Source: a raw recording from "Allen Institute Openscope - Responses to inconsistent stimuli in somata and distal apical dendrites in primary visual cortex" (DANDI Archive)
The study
Head-fixed mice on a running disc were habituated over days to visual stimuli with consistent features (Gabor image sequences, or squares flowing one way). Inconsistent events were then introduced during two-photon imaging of cell bodies or distal apical dendrites of layer 2/3 or layer 5 pyramidal neurons in primary visual cortex.

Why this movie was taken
It is one of many recordings made to compare compartments and follow responses over sessions; the excerpt was not chosen for its content. Awake male mouse 412933 (Cux2-CreERT2;Camk2a-tTA;Ai93, 96 days old), session 4 of 6 deposited; layer 2/3 distal apical dendrites, 50 µm deep (a few cell bodies may lie in the plane). GCaMP6f brightens when calcium rises. Left: fluorescence, fixed contrast. Right: dF/F against each pixel's median in this clip, 0% (black) to +54% (white), dim pixels damped. Single plane, 1.04 µm per pixel, 0-47.58 s, 160 frames about 0.3 s apart, each averaging 9 raw frames, so faster changes are blurred. Authors' motion correction; no bleaching correction stated. Squares flow rightward (nasal to temporal) at 50 degrees/s throughout; 25% reverse from 13.7 to 17.7 s. Recorded running velocity is 0 cm/s; pupil diameter is about 0.20-0.37 mm, with gaps.

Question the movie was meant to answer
Does dendritic calcium activity change when some squares reverse direction, and if so where and when?

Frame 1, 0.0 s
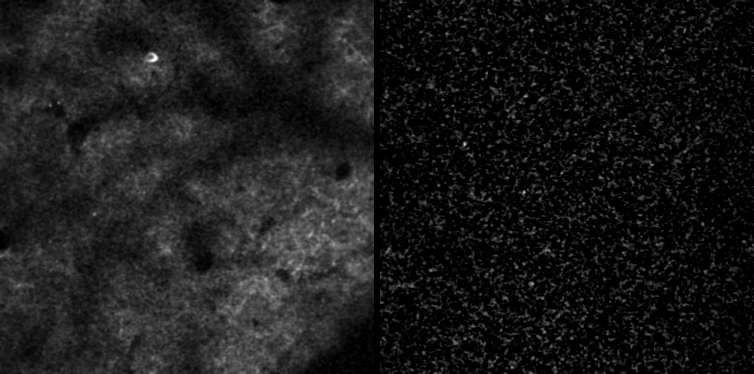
Layer 2/3 pyramidal neurons send apical dendrites up to this depth, 50 µm below the surface of visual cortex, where their thin tuft branches receive long-range feedback, local input and neuromodulatory signals. GCaMP6f in these branches reports calcium entering through NMDA receptors and voltage-gated channels, whether from local synaptic input, dendritic spikes or action potentials travelling back from the soma. In other work, such tufts have been proposed to combine top-down expectation with incoming visual signals. The test here is whether reversing a quarter of the squares in a familiar flow changes that calcium, and in which branches.

For now the flow is consistent and the mouse is still, and the dendrites are mostly quiet. Resting GCaMP6f fills a dense, fine mesh of processes, too interwoven to trace most branches to a parent cell, while unlabelled gaps and a broad dark band are probably blood vessels or their shadows. One compact bright ring could be a small cell body with GCaMP excluded from its nucleus. The dF/F map shows scattered speckle without a lit branch or shared rise, mostly photon noise; the few brighter dots could be dendrite segments or spines with raised calcium, but a single frame cannot establish that.

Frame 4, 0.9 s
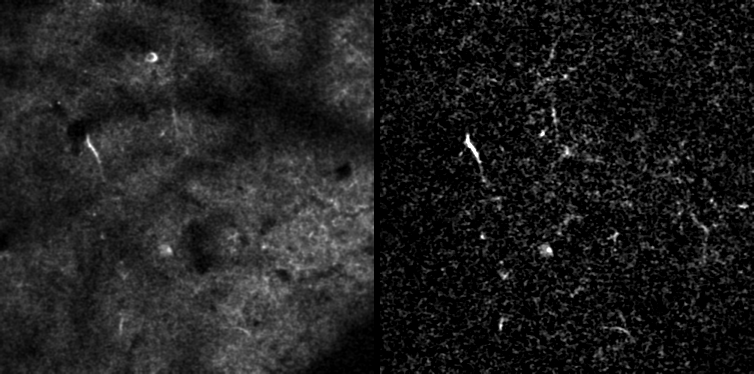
Several dendrites now take up calcium together, ending the quiet start while the flow is still consistent, so this is baseline activity and not a response to reversed squares. A compact rounded profile and a thin kinked branch far from it brighten first, by 0.6 s. By 0.9 s a stout segment beside a vessel-like gap has become the brightest structure, and short stretches of other branches light up across much of the field.

Calcium rises along whole visible stretches within one 0.3 s frame, which suits dendritic spikes or back-propagating action potentials better than input to single spines. Distant branches could belong to one cell's tuft, but the wide spread and two-step onset suggest several neurons, perhaps sharing visual or arousal-related input. The rounded profile may be a small soma or a trunk crossing the plane. The gaps and resting mesh stay in place, so tissue movement is an unlikely cause.

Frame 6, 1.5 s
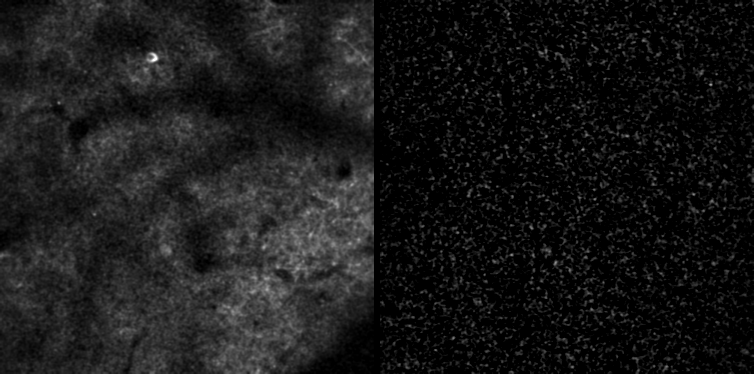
The tufts clear their calcium almost as fast as they took it up, so the burst ends about half a second after its peak and the layer is quiet again. The stout segment beside the vessel-like gap falls from brightest to barely visible by 1.2 s. A decay this quick fits one or a few spikes in dendrites with a large surface for their volume, where pumps and exchangers can remove calcium rapidly.

Not every process follows the same course. The rounded profile stays bright at 1.2 s, perhaps because its larger volume clears more slowly or its cell fired longer. Meanwhile a small cluster of spots and a thin branch on the opposite side of the field light up as others fade, which supports several neurons firing in loose succession.

By 1.5 s all have faded and dF/F is lower across the whole mesh. The mesh keeps the same fine structure as it dims, so shared neuropil activity has probably ended, rather than the plane leaving focus.

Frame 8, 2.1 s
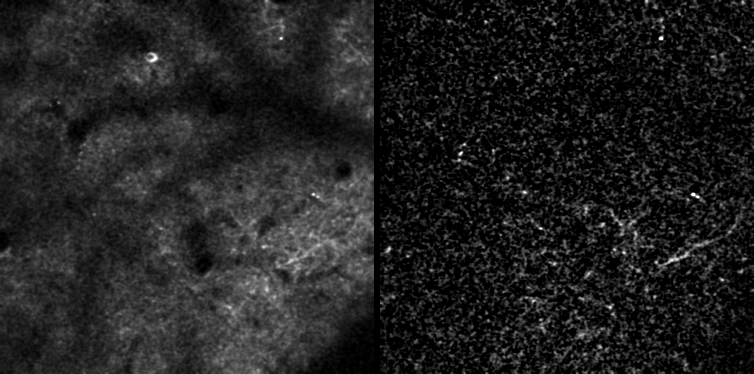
A second wave of dendritic calcium begins after barely half a second of quiet, again during consistent flow, so these tufts are active in bouts without reversed squares. It starts locally: by 1.8 s a pair of adjoining spots and another small spot far from it brighten sharply, and both stay bright at 2.1 s. They could be spines, or short pieces of steeply running dendrites whose remainder lies outside the plane.

By 2.1 s calcium is also up along a branch about 100 µm long and a nearby forked process, with scattered spots elsewhere. A rise along so much of a branch within one frame again suits a dendritic spike or back-propagating action potentials, probably in several neurons.

The whole mesh brightens with them while its fine structure and vessel-like gaps stay as they were. Summed calcium in many unresolved processes could explain this better than different tissue entering focus.

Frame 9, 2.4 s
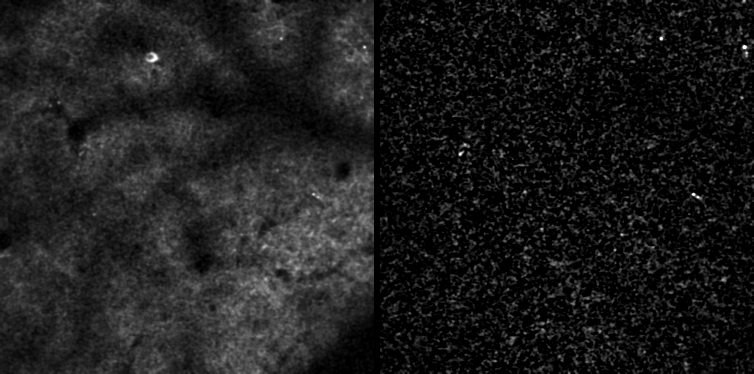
The tufts split into two behaviours: the long branch and the forked process lose their signal within one frame, while a few compact spots stay bright. The adjoining pair has now been active since 1.8 s, and the other early spot and a small cluster across the field also persist. Sustained or repeated calcium entry, or slower clearance, could explain this, and the sites may be spines or steeply running dendrites. A new close group of spots lights up near the field's edge, so activity is still starting at separate places, with the flow unchanged.

The branch's loss fits fast clearance after a brief spike. The whole mesh dims with it, but its texture and the vessel-like gaps do not change, so the branch has probably not simply left focus, and its 2.1 s signal can stand as a dendritic or back-propagating spike. The persistent spots, spanning three frames, are the longest-lasting signals of this bout.

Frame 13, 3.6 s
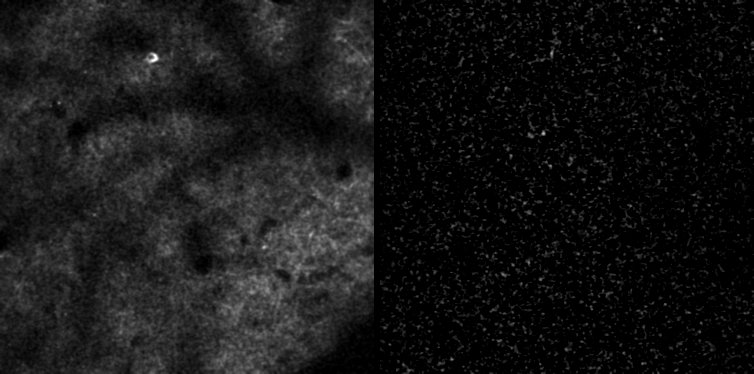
The second bout ends with one more brief round of dendritic calcium at 2.7 s, and the tufts then fall quiet under the same flow. Several short, separate stretches of branch brighten in that frame, mostly in tissue that was quiet at 2.4 s, and are gone by 3.0 s. Their scatter probably reflects several neurons each spiking briefly, though each stretch rests on one frame. The persistent spots fade more gradually: the adjoining pair weakens at 2.7 s and is lost by 3.0 s, about a second after it lit, while the edge group and the other early spot leave faint traces. That tail fits calcium clearance plus slow GCaMP6f unbinding after entry stops.

By 3.6 s only a faint short process and a weak pair of spots stand out, too little to call a new bout. The mesh is dimmer without any change in its fine structure, which suits low shared activity across many unresolved processes. The bright ring shows no dF/F rise, so its brightness probably reflects high resting GCaMP signal, not current firing.

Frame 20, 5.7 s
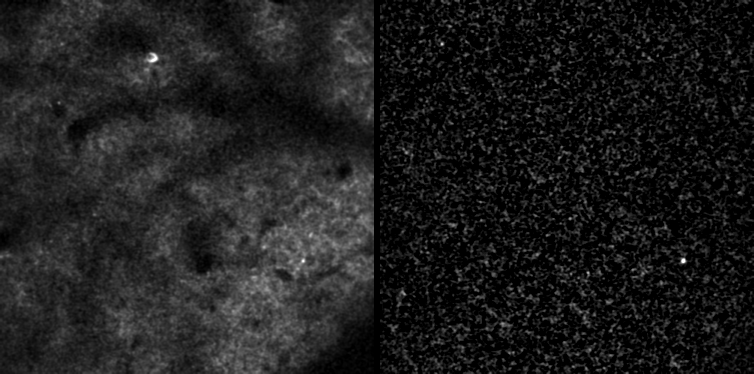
The tufts stay mostly quiet under the unchanged flow, with calcium entering only at a few isolated sites. After near silence through 4.2 s, a compact site in the dense mesh lights strongly at 4.5 s, with a short process near the field's edge. At 4.8 s the compact site is fading while a kinked stretch of branch about 40 µm long and a pair of spots elsewhere are lit, and almost all are gone by 5.1 s. At 5.4 s two spots brighten in the dense mesh, and by 5.7 s they have faded while a stronger one lights nearby. It lies roughly 10 µm from the site of 4.5 s, so it is probably a different one.

Such small, brief signals suit synaptic calcium in single spines, but steeply running dendrites carrying a spike would look the same in one plane. The recruitment of only a few sites contrasts with the field-wide burst at 0.9 s.

The mesh also rises faintly and broadly from 5.4 s with its texture unchanged, so weak shared input to many unresolved processes is possible.

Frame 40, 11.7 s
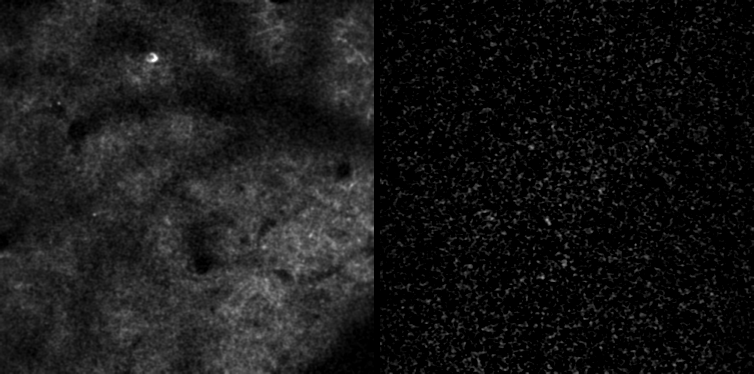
The tufts break their sparse state with another wide burst at 7.2 s, again under unchanged flow. The rounded profile is faintly active at 6.9 s, and one frame later the stout segment beside the vessel-like gap, a trail of pieces running from it, an interrupted upright branch and several spots light together, much as at 0.9 s. Such faithful repetition suits one neuron's tuft, or a small set that fires together, carrying back-propagating or dendritic spikes. Most pieces are weaker by 7.5 s and gone by 7.8 s.

Activity then moves elsewhere. At 8.1 s a branch point and a forked process near the field's edge are active. From 8.7 s a row of two or three bright spots, roughly 30 µm long, beside a round vessel-like gap rises to a peak at 9.0 s, with the rounded profile weakly active again, and only its end spot remains at 9.6 s. Some of these spots were already lit in the 7.2 s burst, so the row is probably one repeatedly active dendrite seen in pieces. A curved branch about 40 µm long follows at 9.9 s.

From 10.8 to 11.7 s almost nothing stands out. This quiet, two seconds before the reversal, is a useful but brief baseline, since bursts arise without any reversal.

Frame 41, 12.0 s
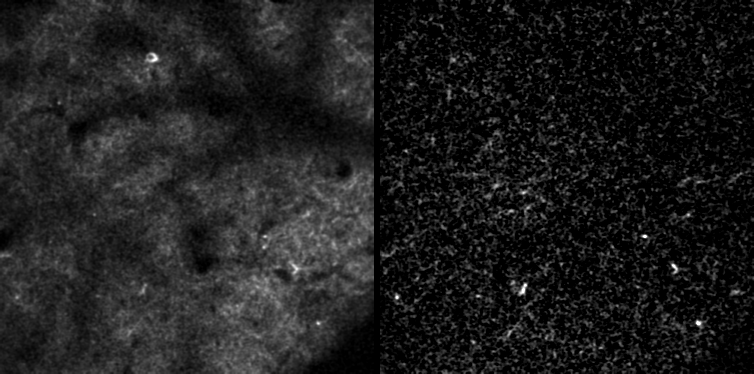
The tufts leave their quiet state abruptly, with several separate sites taking up calcium within one 0.3 s frame, 1.7 s before any square reverses. The strongest are a short segment roughly 15 µm long, a small forked process beside a vessel-like gap, and compact spots far from both, none of which stood out at 11.7 s. Their near-synchrony across the field suggests several neurons sharing an input, perhaps visual or an arousal fluctuation, though one cell's tuft could supply some of them. The forked process lies where the compact site of 4.5 s did, and fits a dendrite carrying a local or back-propagating spike, while the spots could be spines or steeply running branches. The stout segment and its trail are not involved, so this burst recruits a different group from those at 0.9 and 7.2 s.

The whole mesh also brightens weakly with its fine structure and the bright ring unchanged, so weak shared calcium is a more likely cause than refocusing. The quiet I called a useful baseline has therefore ended before the reversal, so activity near 13.7 s cannot be assumed to start from rest.

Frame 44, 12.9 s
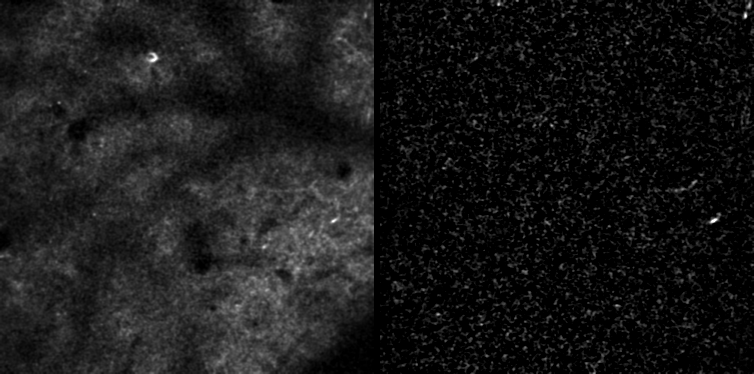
The tufts clear most of the 12.0 s burst within a frame or two, while calcium rises briefly at other sites, still under the unchanged flow. The short segment is only a faint trace by 12.3 s, when a rounded profile roughly 15 µm across lights beside a vessel-like gap, the same one that was active in the 0.9 and 7.2 s bursts. It shrinks at 12.6 s and is gone by 12.9 s. Its size suits the edge of a small soma or a thick dendrite crossing the plane, and its staggered timing argues against a single synchronous event.

The forked process dims at 12.3 s, returns at 12.6 s and vanishes by 12.9 s. The bright ring keeps its form throughout, so this is probably a second spike rather than the process moving in and out of focus. A small group at the field's edge also lights at 12.6 s and lingers at 12.9 s.

By 12.9 s, a short segment in the dense mesh and a faint branch nearby dominate. The layer is again sparsely active shortly before the reversal.

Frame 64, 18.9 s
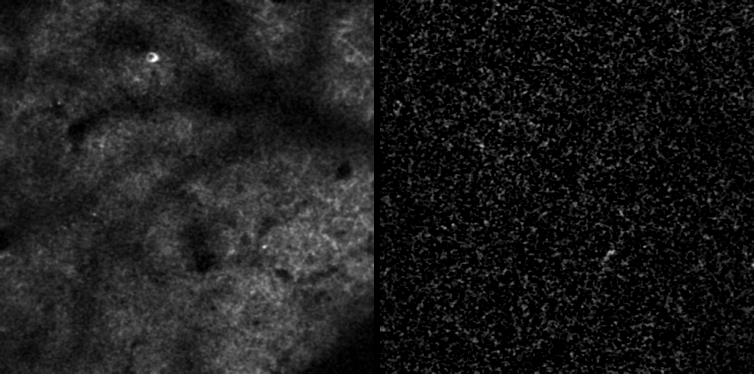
The tufts show no field-wide response to the reversed squares: calcium rises only at scattered sites, never more than a handful at once, while earlier bursts under consistent flow lit far more. The segment active at 12.9 s is dark by 13.5 s, when an oblique segment about 20 µm long lights just before the reversal. One spot in the dense mesh appears at 13.8 s. The busiest moment follows at 14.1 s, 0.4 s into the reversal, with that spot, a few others and a curved branch roughly 80 µm long seen in pieces. These have faded by 14.4 s. This could be a weak, brief response, but is well within the ongoing activity.

A single spot is strong at 14.7 s and almost nothing stands out at 15.0-15.3 s. A few sites act at 15.6-15.9 s. At 16.2 s the adjoining pair and the distant early spot of 1.8 s relight together, so this co-activity arises with and without reversal. Other single spots follow to 16.8 s, then near silence past the return of normal flow.

Two short processes light at 18.6 s and another at 18.9 s, about a second after the flow is restored. Stillness and a small pupil may mean low arousal, and one trial cannot exclude a weak response.

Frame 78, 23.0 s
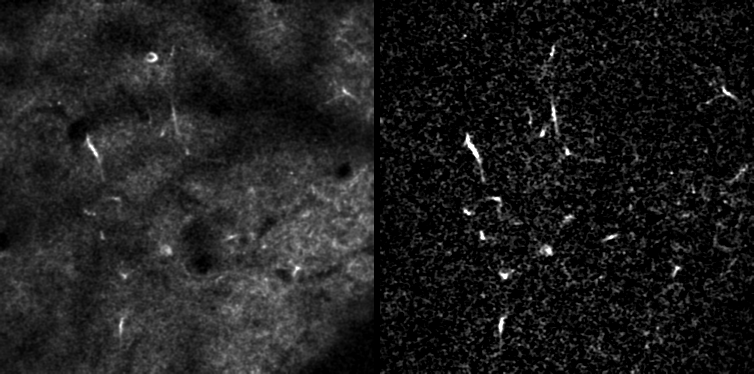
The tufts fire two wide bursts in this stretch, at 19.7 and 23.0 s, two and more than five seconds after normal flow returned. Both light the stout segment beside the vessel-like gap, its trail of pieces and the interrupted upright branch, the set that fired at 0.9 and 7.2 s. Since this set has fired before any square reversed, neither burst needs the reversal as its cause. Aligned pieces spanning over 200 µm, relit each time, look like one neuron's tuft weaving through the plane, and calcium along whole stretches suits dendritic or back-propagating spikes. Other short branches and spots join at 23.0 s, probably in further neurons.

The rounded profile leads both times: it is faint at 19.4 s and strong at 22.7 s, one frame before each burst, as it was at 0.6 and 6.9 s. Between the bursts it fires on its own schedule, intense at 20.3 s and fading through 21.5 s, so it may be a small soma or thick trunk of a different cell. A compact spot at the margin of the dense mesh also stays lit from 19.4 to 20.6 s, which suggests repeated calcium entry. By 22.4 s almost nothing is active.

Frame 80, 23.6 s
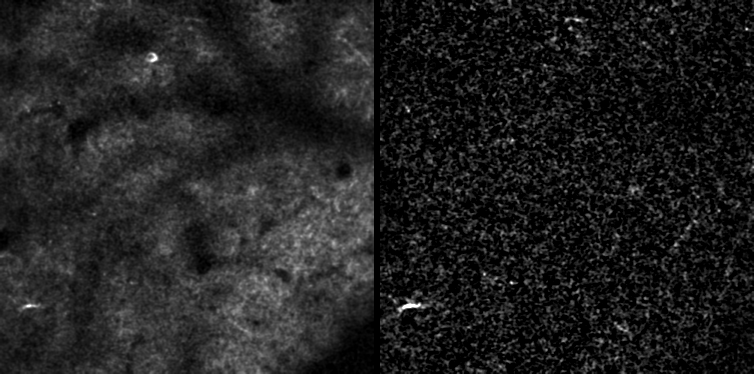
The tufts end this burst in two steps, and calcium shifts to other sites as the first ones clear. At 23.3 s the stout segment is still strong and many of its partners are only weaker, while a small group of processes at the far edge of the field and a short curved process near the middle become active. Recruitment is therefore spread over at least two frames, which fits several neurons firing in loose succession. By 23.6 s nearly all have gone, and a segment roughly 30 µm long, quiet until now and far from the stout one, is the strongest signal left, probably a separate dendrite's spike.

The rounded profile nearly vanishes by 23.3 s, before the thinner branches, but it also lit a frame before them, so its early end need not mean faster clearance. The stout segment's loss within one frame suits brief entry and rapid clearance; the surrounding mesh stays as bright and as sharp, so the plane has not visibly moved.

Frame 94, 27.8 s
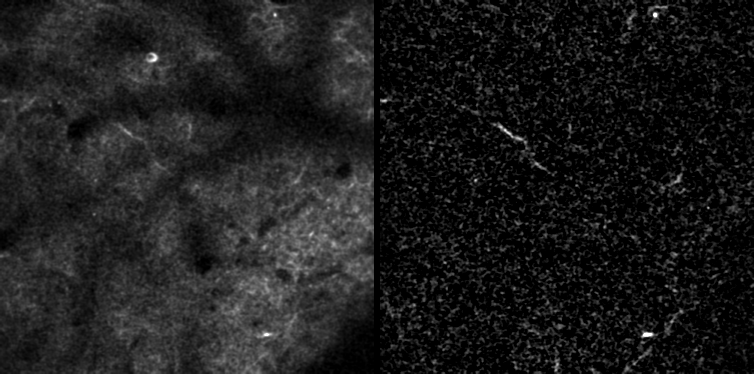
Tuft calcium now moves from one set of branches to another under unchanged flow, in a busy stretch when the recorded pupil (0.37 mm from 24 s) is wider than at any earlier measured time, so arousal may be raised. At 24.2 s a curved branch about 70 µm long is lit through its forks, with beaded pieces beyond it, probably parts of one tuft or a few neighbours weaving through the plane. Calcium on several arms at once suits a dendritic or back-propagating spike that passed the branch points, rather than input to single spines. By 24.5 s it has cleared.

After weaker activity, three spots within about 15 µm are active at 26.3 s, perhaps neighbouring spines or pieces of one dendrite. A compact segment is strong at 26.6-26.9 s and again at 27.8 s. At 27.2 s many separate sites light together: a three-armed branch point, already faint at 26.9 s, a forked process, a group at the field's edge and a short upright branch. That branch, first seen at 26.3 s, peaks here and fades, which suggests repeated or prolonged firing. A thin branch over 100 µm long begins faintly at 27.5 s and is strong at 27.8 s. The stout segment's set takes no part.

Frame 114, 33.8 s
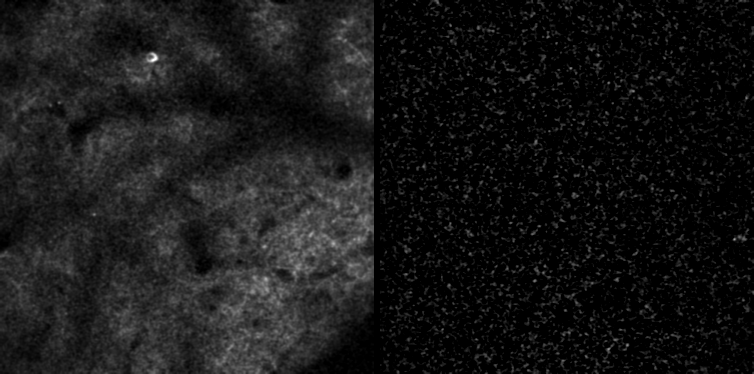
The tufts go from brief activity on whole branches to a few isolated sites, then to near silence, with the flow still consistent. By 28.7 s the long branch has cleared and calcium is instead raised in a broken row of short segments spanning over 100 µm, and in short pieces near the field's edge. The row could be one dendrite weaving through the plane during a dendritic or back-propagating spike, or several neurons active together.

At 29.6 s the short upright branch of 26.3-27.2 s fires most strongly, now with an aligned, interrupted continuation that brings the lit stretch to over 150 µm, and the group at the field's edge that joined it at 27.2 s lights again. The repeated pairing suggests one neuron, or cells that fire together, and the spread along the branch suits a dendritic or back-propagating spike. Only a trace is left at 29.9 s. Three spots follow at 30.5 s, and the upright branch and edge group return weakly at 31.1 s.

After that only a few spots and short processes brighten, different ones at 31.7 and 32.9 s. At 33.8 s no branch stands out and dF/F is low across a mesh of unchanged texture, suggesting less shared activity.

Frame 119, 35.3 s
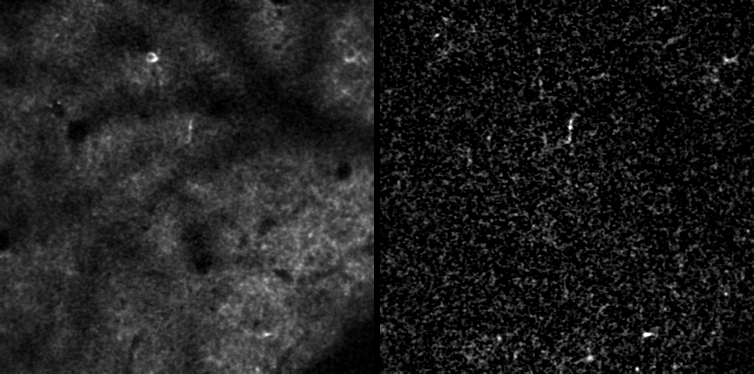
The tufts leave near silence through scattered events at single sites, then calcium rises at several separated places together at 35.3 s, again with no reversal to drive it. Two compact spots about 35 µm apart in the dense mesh are active only at 34.4 s, suiting brief spine input or steeply running dendrites.

The short upright branch lights strongly at 34.7 s, with processes of its usual edge group, is lost at 35.0 s and returns at 35.3 s. The surrounding mesh and ring do not change form through the loss, so this is probably rapid clearance followed by a second spike. It lies where the branch of 27.2 and 29.6 s did, which makes it a repeatedly firing process.

By 35.3 s it is joined by a forked process near the field's edge and an elongated spot that was already faint at 35.0 s and had been active at 26.6-27.8 s, probably in several neurons. The whole mesh brightens diffusely with them, with no sign of a change in depth, so weak shared calcium in unresolved processes is the likelier cause.

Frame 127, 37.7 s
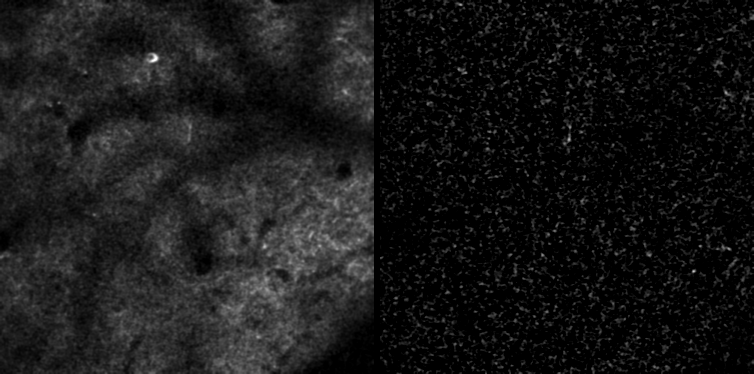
The tufts become active one territory at a time, with calcium moving between distant groups of branches while the flow stays consistent. By 35.6 s the sites of 35.3 s are dark, and a spot and several thin segments in and below the dense mesh are lit instead.

By 36.2 s calcium is up in the stout segment beside a vessel-like gap, two upright pieces and a trail of spots, the same set that fired at 0.9, 7.2, 19.7 and 23.0 s. They span over 300 µm with the dense mesh quiet, and this time the rounded profile is silent, so it is not needed for the set to fire. Such a stable pattern favours one neuron's tuft weaving through the plane during a back-propagating or dendritic spike, though a few neighbours firing together could look alike. The stout and upright pieces fade at 36.5 s and are gone by 36.8 s, when processes near two other edges of the field take over. A looped process follows at 37.4 s.

By 37.7 s the layer is nearly silent. The short upright branch of 35.3 s is faintly back, supporting repeated firing. Its neighbour at 36.2 s lies about 20 µm away, so it is probably a separate branch.

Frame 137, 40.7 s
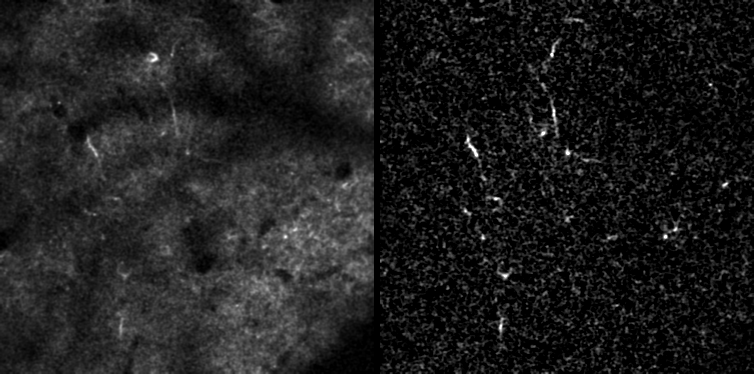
The tufts fire another wide burst at 40.7 s, after about two seconds of near silence under unchanged flow. Before that lull, at 38.0 s, the short upright branch fires again, together with the three-armed branch point and forked process near the field's edge that joined it at 27.2 s. Calcium then rises only in a thin process and a few spots in and around the dense mesh at 38.3 s, and in short pieces near the field's edge at 39.2 s; no branch stands out at 39.8 or 40.1 s.

At 40.7 s the stout segment beside the vessel-like gap is strongly lit, with pieces trailing over 200 µm from it, an interrupted upright branch over 100 µm long, and a few spots in the dense mesh. This is the set of 36.2 s almost piece for piece, so it is probably one neuron's tuft, or neurons that reliably fire together. In layer 5 neurons of awake visual cortex, tuft signals are likewise dominated by tuft-wide transients (PMC6974354).

The mesh brightens diffusely without a visible change in depth. The pupil averages 0.35 mm in 40-42 s, up from about 0.27, so a brief rise in arousal may have helped recruit the burst.

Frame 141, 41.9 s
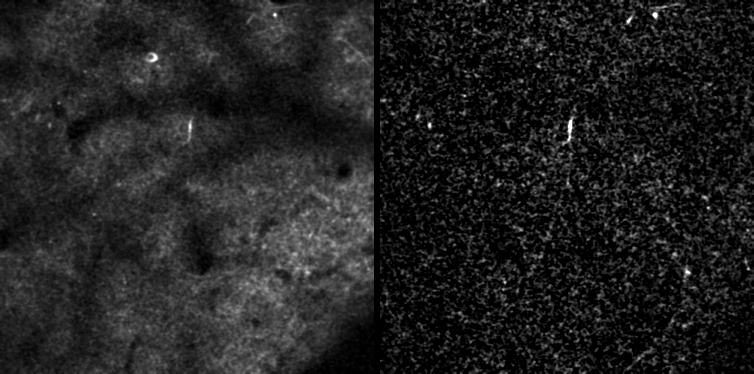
The tufts clear the 40.7 s burst within about two frames, then start firing again at different sites under the unchanged flow. The interrupted upright branch is dark by 41.0 s and the stout segment is only weakly lit, then gone by 41.3 s, which fits brief spikes and quick calcium removal.

One compact spot at the margin of the dense mesh behaves differently: it lights at 41.0 s, remains through 41.6 s and is gone by 41.9 s. It sits where the long-lasting spot of 19.4-20.6 s did, so slow signals seem to be a property of this site. It could be a spine or a steeply running dendrite with repeated calcium entry.

At 41.9 s the short upright branch, roughly 30 µm long, lights abruptly, along with a bright spot and thin processes near the field's edge. It lies nearly 20 µm from the branch of 40.7 s, so it is a separate dendrite, and in the same place as the repeatedly active one of 29.6, 34.7 and 38.0 s, again with the same edge group. It was dark through the stout segment's burst, so the two sets probably belong to different neurons.

